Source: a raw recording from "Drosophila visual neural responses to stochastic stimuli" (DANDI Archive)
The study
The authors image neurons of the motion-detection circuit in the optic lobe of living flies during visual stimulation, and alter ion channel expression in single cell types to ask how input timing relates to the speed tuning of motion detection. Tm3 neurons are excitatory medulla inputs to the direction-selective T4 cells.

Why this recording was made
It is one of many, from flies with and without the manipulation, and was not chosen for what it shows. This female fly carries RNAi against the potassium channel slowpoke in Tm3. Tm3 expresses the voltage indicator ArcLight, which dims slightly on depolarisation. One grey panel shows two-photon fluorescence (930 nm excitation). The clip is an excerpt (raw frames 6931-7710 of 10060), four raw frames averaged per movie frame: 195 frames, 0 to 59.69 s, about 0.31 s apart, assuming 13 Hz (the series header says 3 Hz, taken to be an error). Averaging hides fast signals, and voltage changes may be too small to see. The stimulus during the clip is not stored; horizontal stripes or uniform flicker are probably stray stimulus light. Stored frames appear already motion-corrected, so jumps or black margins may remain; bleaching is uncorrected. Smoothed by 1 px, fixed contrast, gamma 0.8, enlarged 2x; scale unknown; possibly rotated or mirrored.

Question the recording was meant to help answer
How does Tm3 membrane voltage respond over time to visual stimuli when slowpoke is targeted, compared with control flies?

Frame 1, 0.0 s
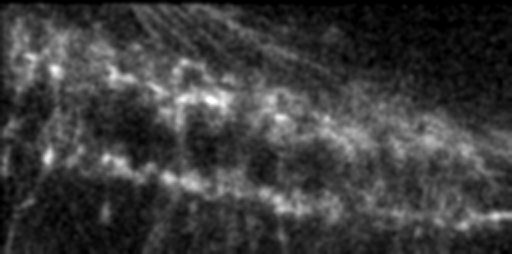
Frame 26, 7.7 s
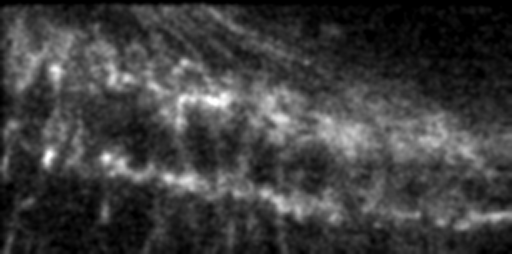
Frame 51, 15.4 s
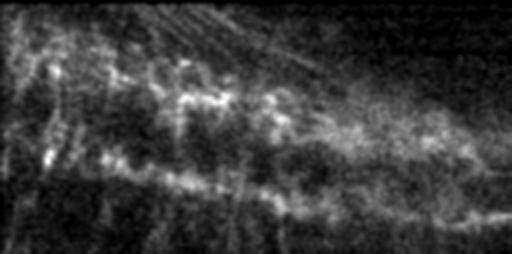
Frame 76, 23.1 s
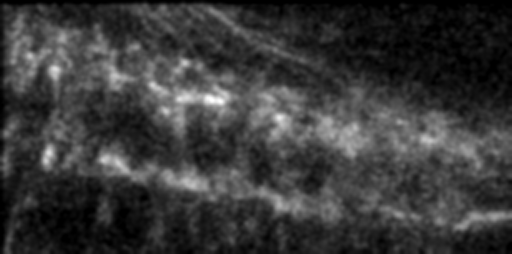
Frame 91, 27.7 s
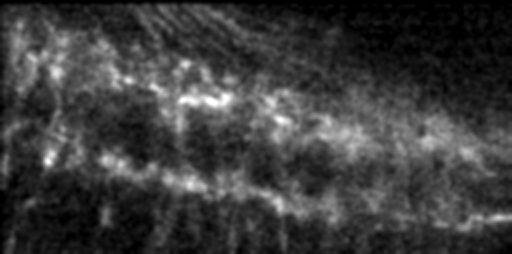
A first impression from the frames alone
A regular 10 s shared ArcLight rhythm across the Tm3 population. Measured in the earlier notes: both strata dim and recover together six times, with lows near 4, 14, 24, 34, 44 and 54 s, about 8% from dimmest to brightest, without a change in arbor shape and with little bleaching. Established: ArcLight dims on depolarisation. Inference: a periodic visual stimulus probably depolarises the population for about half of each cycle. According to the summary, a similar rhythm at nearly the same phase from recording start occurs in two other knockdown flies and two of three controls, so it does not require slowpoke loss. An instrument cycle, stimulus-locked movement or pH change remains possible. The background does not mention the rhythm.

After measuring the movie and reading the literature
Ten-second fly rhythm follows the visual stimulus
The slow ten-second dimming and brightening of these fly visual neurons is real, but it keeps time with a visual stimulus that apparently flickered for about five seconds and then paused for five, and only this one of six flies dims strongly throughout the flicker.

Two tests that the voltage reading needs could not be run: a voltage-insensitive fluorophore and a measure of axial position. The stimulus log was also unavailable. The cause of the dimming therefore stays untested.

The rhythm is real in this slowpoke-RNAi fly. Tm3 fluorescence dims and recovers in 6 of 6 cycles, with a best period of 9.9-10.0 s and a swing near 8%. Outer arbors, inner terminals, fibres and tracts move together, the change scales with brightness, and the background mean barely takes part. In-plane position and sharpness do not follow it. However, a structural residual repeats between odd and even cycles (r 0.51) and partly survives smooth gain gradients (r 0.39). The claim of no shape change is too strong.

The timing can be read from the movies. In unlabelled background, light fluctuates coherently across neighbouring image rows during one half of each 10 s cycle and not during the other, in 6 of 6 flies, three knockdown and three control. Stray light from a flickering stimulus is the natural source. Gate onsets fall within one second of each other relative to recording start, although excerpts come from different parts of the recordings. Background variance alone gives the same gate in 5 of 6; in control 3325 it does not single out 10 s. A clock shared by flies is a stimulus program, not an internal rhythm.

The responses differ. Strong sustained dimming through the flicker occurs in 1 of 6 flies (-7.2+-0.5%). The others show -1.1 to +2.3%, and control 3325 brightens. So the first reader's shared phase holds for the stimulus and not for the fluorescence, and depolarisation for half of each cycle cannot be generalised to Tm3.

A short dimming near the switch from flicker to pause is more repeatable: the cycle minimum in 5 of 6 flies, absent in control 3283, recovering over about 0.5-2 s. A fixed-window test supports it with and without the main fly. It fits a response to the light change, but movement at the switch is not excluded.

Against a simple voltage account, the ramp is far slower than reported ArcLight kinetics (abstract), and regressing motion and background removes about a third of the effect. Depolarisation, axial movement and pH all remain open, in that order.

The source paper could not be opened. The nearest opened paper patched Tm3 under continuous white noise. What is left is mostly an expected stimulus-locked response, of modest interest.

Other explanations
1. Stimulus-evoked axial movement as cause of the main fly's dimming: about 25%, raised after checks found a repeatable structural residual there (also in 3268, r 0.54, and 3325, r 0.36; none in 3187, 3283, 2358). Regression of motion measures removes about a third of the effect. Against: shift and sharpness do not follow the cycle. Axial position cannot be measured. 
2. pH or other slow indicator change: about 20%. The ramp fits; untestable here. 
3. Added stray light as the labelled signal itself: about 3%. Background mean has almost no 10 s term and amplitude scales with brightness. 
4. Laser, detector or scanner cycle: about 2%. Sign and size differ between flies under one gate. 
5. Spontaneous or slowpoke-dependent oscillation: under 2%. The gate has one phase in 3 knockdown and 3 control flies.

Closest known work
Nearest opened: PMC8891015 (passages read), patch clamp of Tm3 and other T4 inputs under 60 Hz binary white noise; Tm3 voltage correlates positively with luminance. Same: Tm3 voltage under stochastic light. Differs: electrical recording, noise lasting 3-20 min, slow drifts removed with a 60 s Gaussian, no slowpoke knockdown, no noise-versus-pause comparison in passages read. Left as new: a slow ramp in one fly and a switch dip in 5 of 6, neither shown to be voltage. 
PMC4242678 (opened in part): ArcLight mechanism; its fluorophore's pH sensitivity is a caution. 
PMC3842285 (not opened, abstract): ArcLight on-kinetics about 10 and 50 ms. 
PMC9474608 (source paper) could not be opened. PMC5606228 and PMC7003801, recalled leads, could not be opened and are not evidence.

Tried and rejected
A square wave fitted the main trace worse (R2 0.56) than a sinusoid (0.64) or a filtered 5 s step (0.67). Total stripe variance in one background patch did not differ between halves (126 versus 138); row coherence across the image replaced this test and did differ. Same-row coherence also exists in the pause (0.11-0.75), so a non-stimulus line noise is present too; only coherence across neighbouring rows is gate-specific. Background flicker did not repeat between epochs (mean correlations -0.11 to 0.02), so no frozen sequence was seen at 0.31 s sampling. The fast relation of background to labelled signal changed sign between flies (-0.44 to 0.65) and is not interpreted. Aligning fluorescence peaks across flies gave concentration 0.79 at 130 raw frames, 0.90 at 129.5 after scanning, not firm. 
Could processing produce it? Averaging four frames cannot create a 10 s cycle but hides and aliases the flicker; excerpting cannot align gates from different start frames. Stored motion correction cannot remove axial movement. All seconds depend on the assumed 13 Hz.

